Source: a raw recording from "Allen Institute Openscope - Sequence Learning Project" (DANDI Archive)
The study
Head-fixed mice on a running wheel passively watch three 2 s natural movie clips (A, B, C) while four visual cortical areas are imaged at two depths each, before, during and after training on the fixed sequence A-B-C. It asks whether cortical neurons come to predict a learned sequence, and whether this is common to several areas.

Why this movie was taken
It is one excerpt of many recordings, not chosen for what it shows, and may be uneventful. It comes from the random-order block (A, B, C and grey screen, 2 s each, back to back) after 500 A-B-C repeats, 63 min into a training session; two earlier training sessions are on record. Awake female mouse 686385 (164 days, Cux2-CreERT2;Camk2a-tTA;Ai93), lateromedial visual cortex (LM), 260 µm deep, two-photon. GCaMP6f in upper-layer excitatory neurons brightens when a cell fires. Left: fluorescence. Right: same field as dF/F against each pixel's median in the clip, black 0% to white +39%; flickering speckle is noise. 142 frames, about 0.42 s apart (4 raw frames averaged), 0-59.26 s; 1.18 µm pixels; motion-corrected, cropped and smoothed. Mean running speed is 0 cm/s throughout. Averaging blurs fast transients.

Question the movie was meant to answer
Which cells, if any, change in fluorescence, when, and is there any relation to clip or grey-screen onsets?

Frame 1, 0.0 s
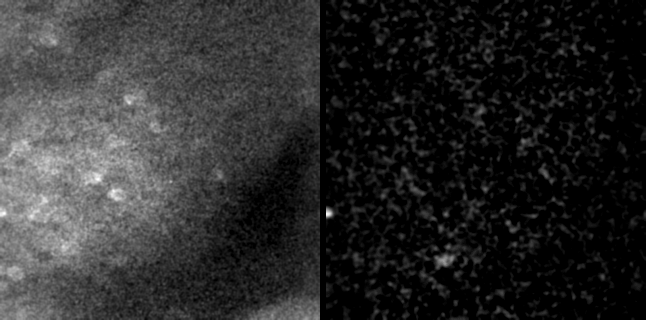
The field holds upper-layer excitatory neurons of LM, a higher visual area that receives strong input from V1 along with thalamic and feedback input. When such a neuron spikes, calcium enters through voltage-gated channels and binds GCaMP6f, which brightens within tens to hundreds of milliseconds and fades over roughly a second as calcium is pumped out. Layer 2/3 cells typically fire sparsely, held down by local inhibition, so each 2 s clip should recruit only a few. With clips and grey screen now shuffled after 500 A-B-C repeats, the recording can probe whether responses depend on the clip itself or on what the mouse has learned to expect.

At the start, the population is mostly quiet. A few somata stand out from the diffuse glow of dendrites and axons, some as rings because the indicator is largely excluded from the nucleus, but most sit near their own medians, so their brightness reflects baseline calcium and expression rather than current firing. One cell at the field's edge is well above its median and probably fired recently; a weaker patch in the lower part of the field, with no obvious soma beneath it, may be a dim cell or neuropil. The dark band is probably a blood vessel's shadow. The mouse is stationary, and the recorded stimulus times put it 1.2 s into clip C, but one frame cannot show whether C drove either signal.

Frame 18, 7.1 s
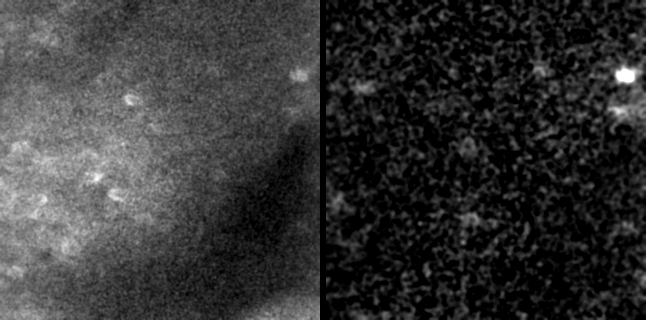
The population fires sparsely, with different neurons taking turns as the stimuli change. The edge cell has faded by 0.4-0.8 s and brightens again at 1.3 s, so it probably fired twice. At 1.3 s, half a second into clip A, a neuron beside the vessel shadow also brightens past the top of the scale. It has lost about three quarters of its signal 0.4 s later and is near baseline by 2.5 s, which fits a brief burst followed by calcium clearance. Two adjacent neurons in the denser cluster respond at 3.4 s, 0.6 s into C. One of the two bright adjacent somata is active at 4.6-5.0 s, and a neuron low in the field then stays active through 5.5-6.7 s, during grey, which suggests repeated spiking. At 7.1 s, just after A returns, a previously dim neuron near the far edge is strongly active, with a weaker signal just below it.

The whole field also brightens mildly at 3.4, 5.0 and 7.1 s, each time within about 0.7 s of a stimulus switch. Shared input to the neuropil would do this; in V1, neuropil responses to visual stimuli are more reliable than those of neighbouring somata (PMC5519560). Each soma has so far responded too few times to tell a clip response from spontaneous firing.

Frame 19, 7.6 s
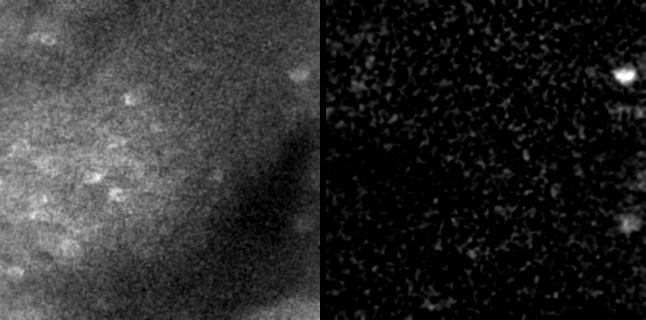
The previously dim neuron near the far edge is still strongly active 0.8 s into clip A, its GCaMP6f signal only slightly weaker and still close to the top of the scale. Most isolated transients here lose more than half their signal in 0.4 s, so such slow loss suggests continued spiking. The weaker signal just below it has largely faded.

A soft patch of raised signal has strengthened within the vessel shadow, where a faint round body is just visible. It is well above that spot's own noise, so it is probably a dim neuron firing, although low baseline fluorescence there exaggerates small changes.

The mild field-wide rise has already gone. Cell positions and outlines stay within their usual frame-to-frame variation, so a focus shift is not needed to explain it. GCaMP6f can fall by half in a few tenths of a second (PMC4177405), so a brief, shared neuropil response to the switch could clear this quickly. The bright neuron stays active while the neuropil falls, which marks its signal as its own.

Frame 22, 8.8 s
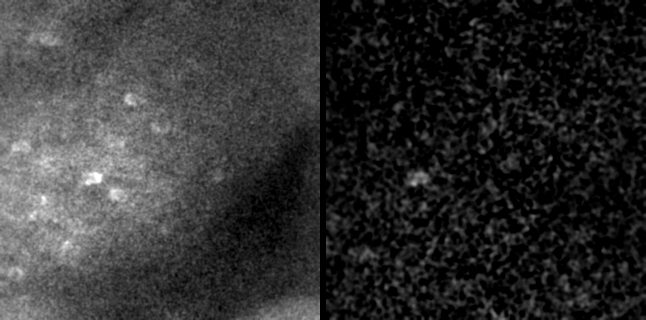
The neuron active near the far edge falls silent late in clip A, and activity passes to other cells as A ends. Its signal drops well below the top of the scale by 8.0 s and is near baseline by 8.4 s, a pace that fits GCaMP6f releasing calcium as the cell clears it after a burst. The weaker patch in the vessel shadow fades alongside it and is gone by 8.4 s. Cell outlines elsewhere do not change with these losses, so both cells more probably stopped firing than slipped out of focus.

Another neuron, near the opposite upper edge, is mildly active at 8.0 s and mostly faded 0.4 s later, perhaps after only a few spikes. At 8.8 s, just as A gives way to grey, one of the two bright adjacent somata in the denser cluster brightens while the other does not, so that cell probably fired. It could be responding to A's last images, to A's disappearance or to the arrival of grey, and a single transition cannot separate these from chance.

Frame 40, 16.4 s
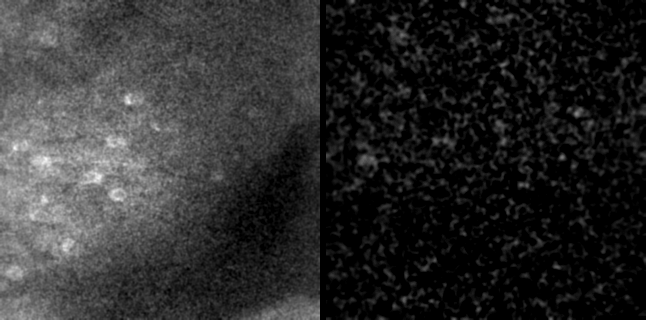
The neuron above the denser cluster fires strongly twice while most of its neighbours stay quiet. Near baseline at 10.9 s, it exceeds the dF/F scale at 11.3 s, 0.5 s into the second of two consecutive grey periods, stays high until 12.6 s and has lost most of its signal by 13.0 s. So long a plateau implies repeated spiking. Fine extensions from the soma at 11.3 s may be proximal dendrites, where back-propagating spikes would also admit calcium. The signal has two lobes about 14 µm apart whose relative strength changes between frames, so an adjoining cell is probably active too.

Before that, early in the first grey, a dim neuron at the cluster's margin toward the vessel shadow is active at 9.2-9.7 s, a lower cluster cell brightens strongly at 9.7 s, and another follows at 9.7-10.1 s. The neuron above the cluster fires again at 15.6 s, 0.8 s into clip B, together with a dim neuron near the upper edge; its own signal is largely gone at 16.0 s while that neuron fades more slowly. At 16.4 s a faint rise marks one cluster soma. Firing in both grey and B means that no single clip explains this neuron.

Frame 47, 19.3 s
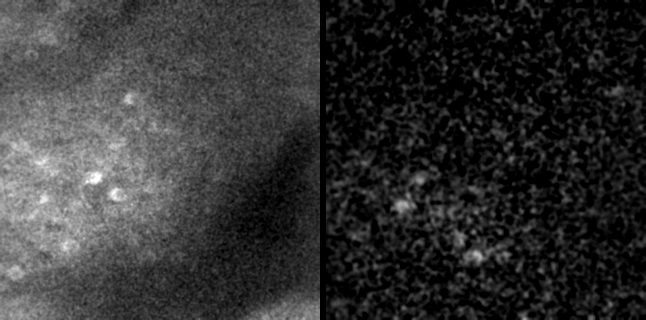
Two neurons in the denser cluster fire strongly one after the other while most of their neighbours stay quiet. The soma with the faint rise at 16.4 s exceeds the top of the scale by 16.8 s, as clip A begins, so that rise was probably the start of its activity. It is still bright at 17.2 s, about halves by 17.7 s and leaves a weak, slowly fading remnant to 18.5 s, as expected when firing stops and calcium is cleared. A dim neuron below the cluster is briefly raised at 17.2 s, within half a second of A's onset.

The second soma, near baseline at 18.5 s, surges at 18.9 s as A gives way to C and has lost about half its signal by 19.3 s, which is ordinary for an isolated burst here. It is the same soma that brightened at 8.8 s, when A gave way to grey. The shared feature is A's ending rather than the stimulus that follows, although two events could still coincide by chance. By 19.3 s weaker signals appear in a dim neighbour, one of the pair active at 3.4 s, and near the cluster's lower margin.

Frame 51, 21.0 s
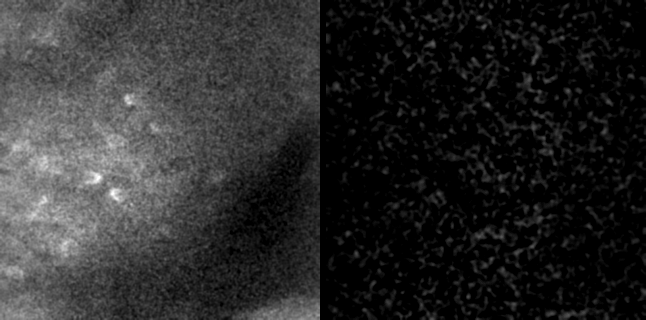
Several neurons become active about a second into clip C and then fall silent together. The neuron above the denser cluster fires a third burst: it is close to the top of the scale at 19.8 and 20.2 s and mostly gone by 20.6 s. It follows its bursts at 11.3 and 15.6 s by similar gaps of about 4 s. Its signal again spans two lobes, and the fainter one weakens first, which favours an adjoining cell over a dim nucleus dividing one soma.

Below it, a dim cell in the cluster and one at its lower margin weaken at 19.8 s and recover at 20.2 s, while a dim neuron just below the cluster is active in both frames. By 20.6 s all these signals are gone, and the surrounding neuropil returns to its usual level. Cell outlines do not soften at that moment, and losing most of a transient in 0.4 s is common here, so calcium clearance after firing stops is enough to explain the quiet at 21.0 s.

The three bursts above the cluster fell in grey, B and C, each 0.5-1.0 s after a switch, so they do not mark the return of one clip.

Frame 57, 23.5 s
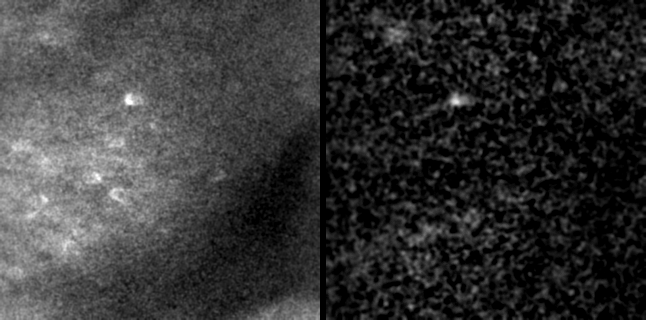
The neuropil falls to its lowest level so far while grey is on screen, and sparse firing continues in two well-separated neurons. Visual drive from the clips is then absent, and the whole field dims together at 21.4 s without any change in cell outlines. The dim neuron at the cluster's margin toward the vessel shadow, probably the one active at 9.2-9.7 s, brightens strongly at 21.9 s, is still strong at 22.3 s and is back near baseline by 22.7 s. It rises while the tissue around it stays dark, so this is its own burst. Both of its events fell within grey periods, which could reflect a preference for blank screen or chance.

A dim cell above the cluster is weakly raised at 22.3-22.7 s, probably from a few spikes at most. At 23.5 s, 0.7 s into clip B, the neuron above the cluster fires a fourth burst as the whole field brightens. Its bursts now begin 4.3, 4.2 and 3.7 s apart, always within about a second of a stimulus switch but under grey, B, C and B again. It is therefore not selective for one clip, and the spacing may be a rhythm of its own.

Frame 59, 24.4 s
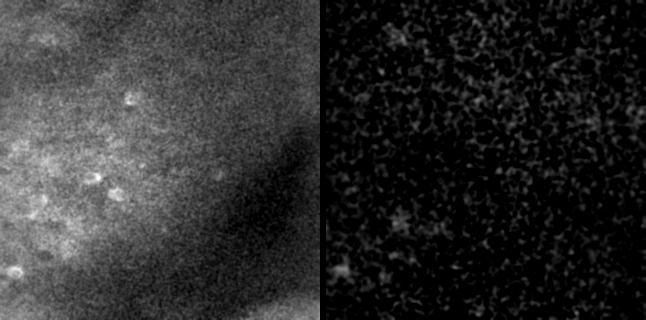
Activity passes briefly to a neuron near the upper edge, about a second into clip B, while the soma above the cluster returns toward baseline. The upper neuron, already weakly raised at 23.5 s, brightens strongly at 24.0 s and leaves only a faint trace by 24.4 s. It is probably the dim neuron that fired at 15.6 s, and then as now it was active with the soma above the cluster about a second into B. Two of two B presentations make a B response plausible, though still untested against chance.

The soma above the cluster loses about two thirds of its signal within 0.4 s. That matches the fall of other isolated transients in this field, so calcium clearance is sufficient and its 23.5 s event was probably real firing. The mild field-wide rise persists at 24.0 s and has gone by 24.4 s, without cell outlines blurring or sharpening beyond their usual variation.

By 24.4 s a ring-shaped neuron near the lower edge and a diffuse patch in the lower cluster are slightly raised while the neuropil darkens. A few spikes would explain the ring, because its rise opposes the field's fall.

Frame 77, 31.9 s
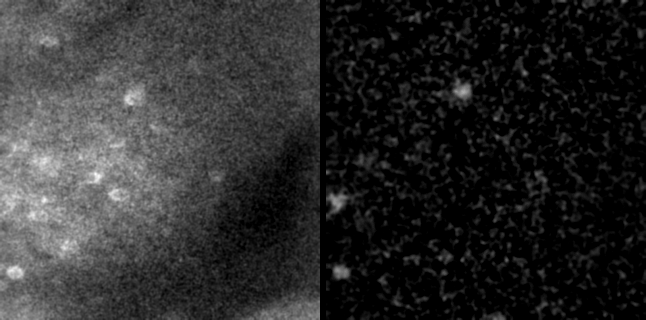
The population stays sparse, and its strongest event comes from the ring-shaped neuron near the lower edge. Quiet at 29.4 s, it brightens at 29.8 s, one second into clip A, stays past the top of the dF/F scale from 30.3 to 31.1 s and is only modestly raised at 31.9 s. Holding so high for about a second requires repeated spiking, here spanning the change from one A to a second A. At 31.1-31.5 s, within half a second of that second A, the dim neuron below the cluster also fires, as it did after A's onset at 17.2 s.

Before that, a partly cropped cell or process at the field's edge is bright at 25.6 s. At 26.9 s a dim neuron at the cluster's margin brightens, with a diffuse patch below; it lies about 40 µm from the cell active at 21.9 s, so it is a different neuron. A ring-shaped neuron above that margin is weakly active at 26.1 s and strongly at 27.3 s, during grey. The field is quiet at 29.4 s.

At 31.9 s moderate activity appears just above the bright soma over the cluster. It is about 15 µm from both lobes seen earlier, so it is probably a further neuron rather than the fainter lobe.

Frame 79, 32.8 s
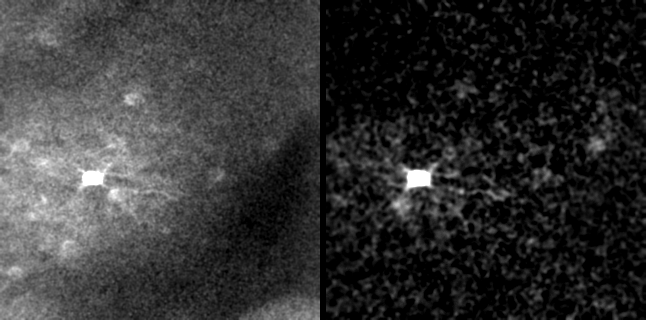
One neuron in the denser cluster fires what is probably an intense burst, the strongest event so far, just as clip A ends and grey begins. It shows no rise at 32.4 s, yet by 32.8 s its soma saturates the fluorescence as well as the dF/F scale. This is the same soma that fired at 8.8 and 18.9 s, and each time A had just ended, whether grey or C came next. It could be driven by A's closing images or by their removal. Because B always followed A in training, it could also be signalling the moment when B is due. It stayed quiet when A was followed by A at 30.8 s, so A's ending does not drive it every time.

Several proximal dendrites light up with the soma, and a fine process can be followed toward the vessel shadow, although its connection to this soma is not fully traceable. Back-propagating spikes opening dendritic calcium channels would explain this, with synaptic or local dendritic calcium possibly adding to it. A patch just below the soma matches the position of a neuron active at 3.4 and 19.3 s, so it is probably that cell, not scattered light.

The new signal above the cluster persists at 32.4 s and then fades, and the two edge patches have largely gone.

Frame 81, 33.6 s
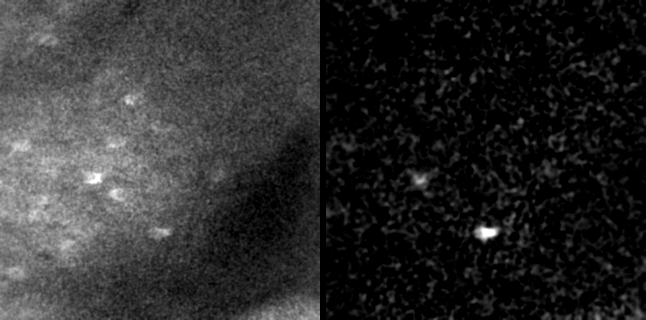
Strong firing spreads from the cluster neuron to a second cell nearer the vessel shadow, about 0.4 s later and early in the grey period. The second soma shows no clear rise at 32.8 s, far exceeds the dF/F scale at 33.2 s and remains strong at 33.6 s. A straight process, probably a dendrite, briefly lights up from it toward the cluster, so a real burst is likely. It is the dim neuron that fired at 9.2 and 21.9 s, again during grey, which makes a response to the blank screen or to a clip's removal more plausible. Weak signals in a soma beside the vessel shadow and at the near edge accompany it.

The first neuron loses its dendritic signal by 33.2 s while its soma stays bright. Thin dendrites clear calcium faster than somata because of their high surface-to-volume ratio. Its soma then falls to roughly half its 33.2 s level by 33.6 s, within the usual range for transients here, so no tissue movement is needed.

The patch below the first soma outlasts the haze until 33.2 s, as expected of a weakly active neighbour. The two strong cells could both respond to A's replacement by grey, share input or coincide by chance.

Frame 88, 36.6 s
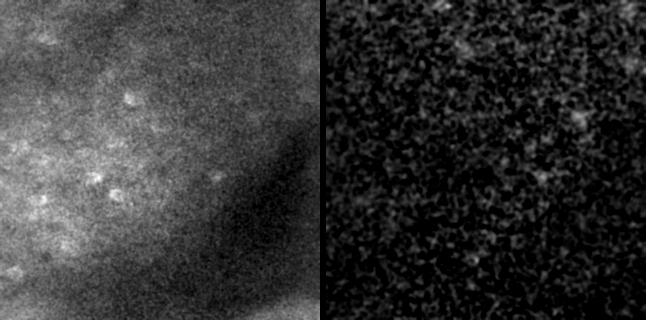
The two neurons that fired in succession both fall quiet, and the population stays nearly silent for about 2 s. The neuron nearer the vessel shadow is weaker but still bright at 34.0 s, and only a trace remains by 34.5 s, as expected when firing stops and calcium is cleared. Its soma then almost merges into the background, so its low resting signal had hidden it before the burst. The first neuron's signal levels off at 34.0 s before fading, perhaps with a few extra spikes.

Grey is on screen throughout, because two grey periods follow one another from 32.8 to 36.8 s. Loss of clip-driven input could therefore explain much of the quiet, although the neuron above the cluster fired strongly in the earlier pair of grey periods, so grey does not enforce silence.

At 36.6 s, about when grey gives way to C, the neuropil brightens mildly across the field, and a dim soma beside the vessel shadow and a patch farther up rise slightly more. Cell outlines show no unusual change, so shared input is likelier than refocusing.

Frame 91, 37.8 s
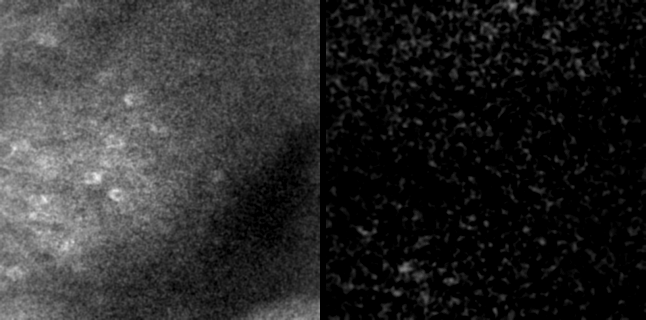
The population remains nearly silent into clip C, and the mild neuropil rise drains away over about 1.2 s, with no neuron producing a strong transient. The patch high above the vessel shadow weakens at 37.0 s, leaves a trace at 37.4 s and is gone by 37.8 s, and the dim soma beside the shadow also loses its small signal. This graded decline resembles clearance of GCaMP6f calcium after a brief, shared input, such as one evoked by C's onset at 36.8 s, and cell outlines stay within their usual variation.

By 37.8 s a weak, local rise appears in the lower part of the cluster, probably from a faintly active cell there.

The near-silence now lasts over 3 s. Most of it falls within two consecutive grey periods, when little visual drive is expected, but it continues through the first second of C. These neurons are apparently not recruited by C's opening, or their responses are too weak to see: in mice of this line imaged over a wide field, most events of one or two spikes go undetected (PMC8060029).

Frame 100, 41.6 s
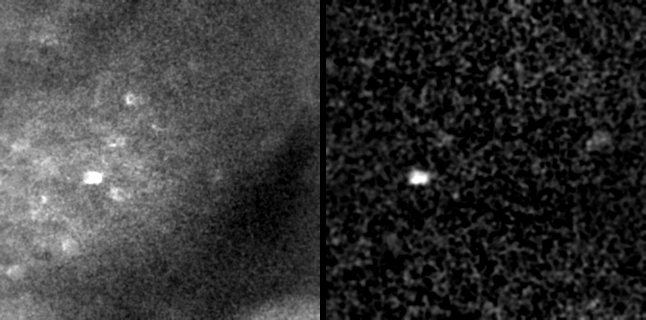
The near-silence ends as separate neurons fire in turn, ending with an intense burst in one of the two bright adjacent somata of the denser cluster. That soma is quiet at 40.3 s and saturates at 40.8 s, as clip A gives way to B. It is the soma that fired at 8.8, 18.9 and 32.8 s, each time as A ended. This is the trained order, A then B, yet the cell also fired when grey or C followed A, so it need not be responding to B's images. Several proximal dendrites light up with it at 40.8 s and have faded by 41.2 s, as at 32.8 s, while the soma stays past the top of the scale until 41.6 s. Back-propagating spikes would again explain this. Its bright neighbour shows no matching rise.

Before this, lower and middle cluster cells are weakly active at 38.2 and 38.7 s. At 39.1 s a neuron near the upper edge brightens strongly for one frame; it lies over 100 µm from the one active at 24.0 s, so it is a different cell. The dim neuron below the cluster fires at 39.1-39.5 s, within half a second of A's onset, as at 17.2 and 31.1 s. At 40.3 s a ring-shaped neuron above the cluster is briefly active.

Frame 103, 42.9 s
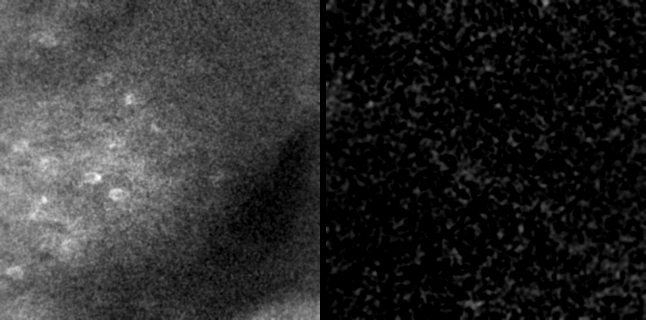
The burst in the denser cluster ends within clip B and the population slips back to near-silence, broken only by a weak transient in a dim neuron near the lower edge. The burst neuron falls from near the top of the dF/F scale at 41.6 s to a weak remnant at 42.0 s and approaches baseline over the next second. Firing has probably stopped and calcium is clearing; losing half the signal or more in 0.4 s is usual for these cells. The mild field-wide rise at 41.6 s drains away over the same second, leaving a diffuse glow low in the field at 42.0 s, which fits neuropil calcium raised during B.

The lower-edge neuron brightens at 42.4 s, when a faint round body becomes visible there, and leaves only a trace by 42.9 s. The surrounding tissue is darkening meanwhile, so a few spikes explain it best. It lies about 160 µm from the ring-shaped cell active at 30.7 s, so it is a different neuron.

A weak patch beside the vessel shadow at 41.6 s disappears by 42.0 s, too briefly to interpret.

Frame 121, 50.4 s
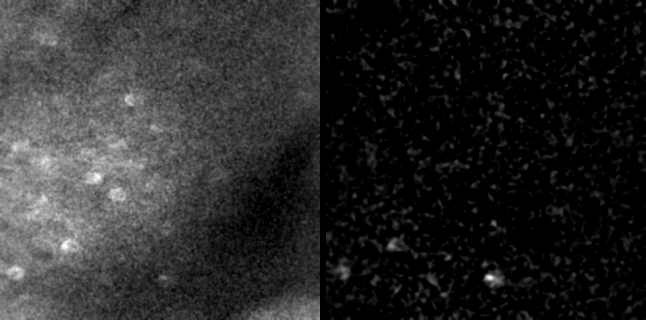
The population resumes firing and builds to several neurons active together just after a switch from clip A to B. At 43.3 s, half a second into C, the lower of the pair active at 3.4 s fires, again early in C. Another cluster soma follows at 44.1 s. Then A plays twice. Within half a second of each onset the ring-shaped neuron below the cluster fires, saturating at 45.4 s and again at 47.5 s; it is the dim neuron that followed A at 17.2, 31.1 and 39.1 s. The far-edge neuron active at 7.1 s joins it at 45.0-45.4 s, once more just after A's onset. At 47.9 s a cell above the cluster rises weakly.

The soma that fires as A ends is modestly active at 47.1 s, when A follows A, and strongly at 49.2-49.6 s, after A gives way to B. At 49.6 s it shares the field with the ring-shaped neuron, a lower cluster soma and a dim neuron toward the vessel shadow. That dim neuron had already exceeded the scale at 48.8 s, does so again at 50.0 s and is still active at 50.4 s, so it spikes repeatedly.

Repeated pairing with A's onset or ending makes stimulus drive likelier than chance for the ending cell, and suggests it for the ring-shaped one.

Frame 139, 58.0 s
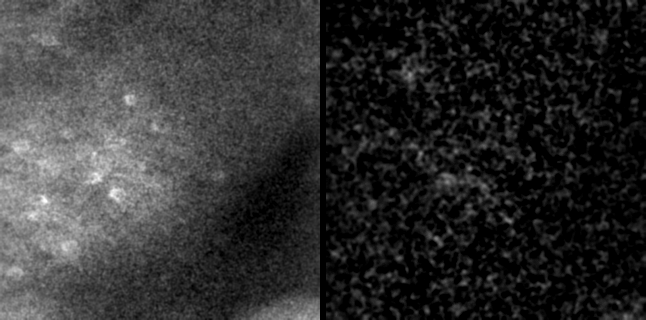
Activity passes among the dim neuron toward the vessel shadow, the denser cluster and the near edge before the population quietens again. The dim neuron stays bright to 51.3 s, nearly fades by 51.7 s and fires more weakly at 53.8 and 55.1-55.5 s. At 53.0 s, as clip A gives way to B, a cluster cell almost invisible at rest exceeds the dF/F scale, while the soma that fires as A ends and its neighbour below rise moderately. The other bright soma and most of the neuropil stay unchanged, so this is local firing, and all three are near baseline by 54.2 s. The ending soma has now fired clearly at seven of nine A endings and at none of the other switches.

The ring-shaped neuron near the lower edge, last strongly active at 29.8-31.5 s, fires two bursts. It reaches the top of the scale at 52.1 s and declines through 53.0 s, then saturates at 54.2-54.6 s and fades unevenly to a trace by 56.7 s. At 54.6 s a neuron far above the vessel shadow exceeds the scale for one frame, and at 55.5 and 55.9 s two lower cluster cells fire in turn.

By 58.0 s only a mild rise remains, slightly stronger on the vessel side of the bright pair.

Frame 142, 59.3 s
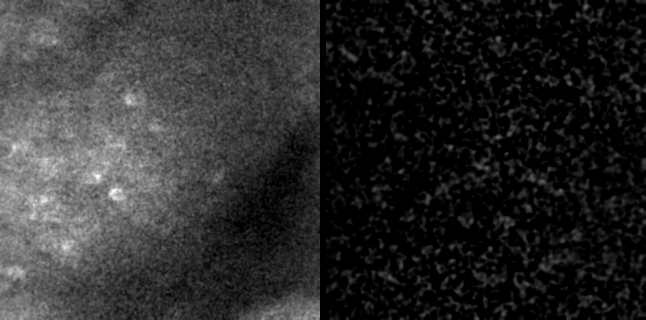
The population ends as it began, mostly quiet, with weak activity on the vessel side of the two adjacent bright somata. A diffuse patch there, already faint at 58.0 s, strengthens at 58.4 s alongside a dim soma nearer the vessel shadow and a weaker spot below. All this falls late in a grey period, so it is not evoked by a clip's onset. Both main signals weaken by 58.8 s and are gone by 59.3 s, as after modest firing with calcium clearance. They are weak enough that slight movement in depth cannot be excluded, but the steady decline needs none. At 58.8 s the dim neuron that fired repeatedly from 48.3 to 55.5 s is weakly raised for one frame.

Across the minute, different neurons fired sparse bursts, and several fired again. One cluster soma fired reliably as A ended, whatever came next, except that it was weak or silent when A repeated. Its firing is therefore tied to the stimuli and not merely spontaneous. A response to A's ending and an expectation of B would occur at the same moment, so this block alone cannot separate them.

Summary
Layer 2/3 excitatory neurons in LM receive input from V1, thalamus and feedback pathways, while local inhibition typically keeps their firing sparse. Spikes admit calcium, which brightens GCaMP6f until the cell clears it. Over this minute, different neurons produced brief, mostly isolated transients against a quiet population, and several fired repeatedly. The neuron above the denser cluster burst at 11.3-12.6, 15.6, 19.8 and 23.5 s. One of two bright adjacent cluster somata fired at 8.8, 18.9, 32.8, 40.8, 47.1, 49.6 and 53.0 s, with its proximal dendrites lighting up at 32.8 and 40.8 s. A ring-shaped neuron near the lower edge fired for over a second from 29.8 s, and again at 52.1 and 54.2 s. A second ring-shaped neuron, below the cluster, fired at 31.1, 39.1, 45.4, 47.5 and 49.6 s, among other times. Near-silence from about 34.5 to 38 s fell mostly within two consecutive grey periods. Cell positions and outlines stayed steady, so most changes are activity rather than movement.

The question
The movie, read with the recorded stimulus times, answers this in part. A minority of neurons change, and at least one is tied to the stimuli. The cluster soma fired clearly at seven of nine endings of clip A, and at none of the other 20 switches. This survives shuffling the stimulus order with all 26 cells examined considered together (p < 0.001). The whole field also brightens slightly about 0.4 s after switches (p about 0.01), as it does in another LM session from this mouse but not in a V1 session. Two other links are suggestive only: the ring-shaped neuron below the cluster fired early in six of nine A presentations against two of 20 others, and a dim neuron toward the vessel shadow fired in three of eight grey periods and in no clip. Most other events show no demonstrable relation to onsets in one minute. Learned expectation cannot be tested without recordings from before training.

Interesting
First, the cluster soma fires at the moment when training would have delivered B, whether B, C or grey actually follows; it is weaker or absent when A repeats. I am confident of the timing, but not of its cause: A's closing images, their removal or expectation of B would look alike. The same cell before training, and trials that cut A short or extend it, would separate them.

Second, the field-wide rises after switches probably reflect shared input to dendrites and axons. In V1, neuropil responses to visual stimuli are more reliable than those of nearby cells (PMC5519560). Confidence is moderate, because screen light reaching the detector was not excluded. Recording with a blocked eye would test it.

Third, the soma's dendrites light up in the first frame of its two largest bursts and fade within 0.4 s while the soma stays bright. Rapid dendritic clearance after back-propagating spikes fits this; confidence is moderate. Faster imaging of dendrites and soma together would show whether every burst invades the dendrites.

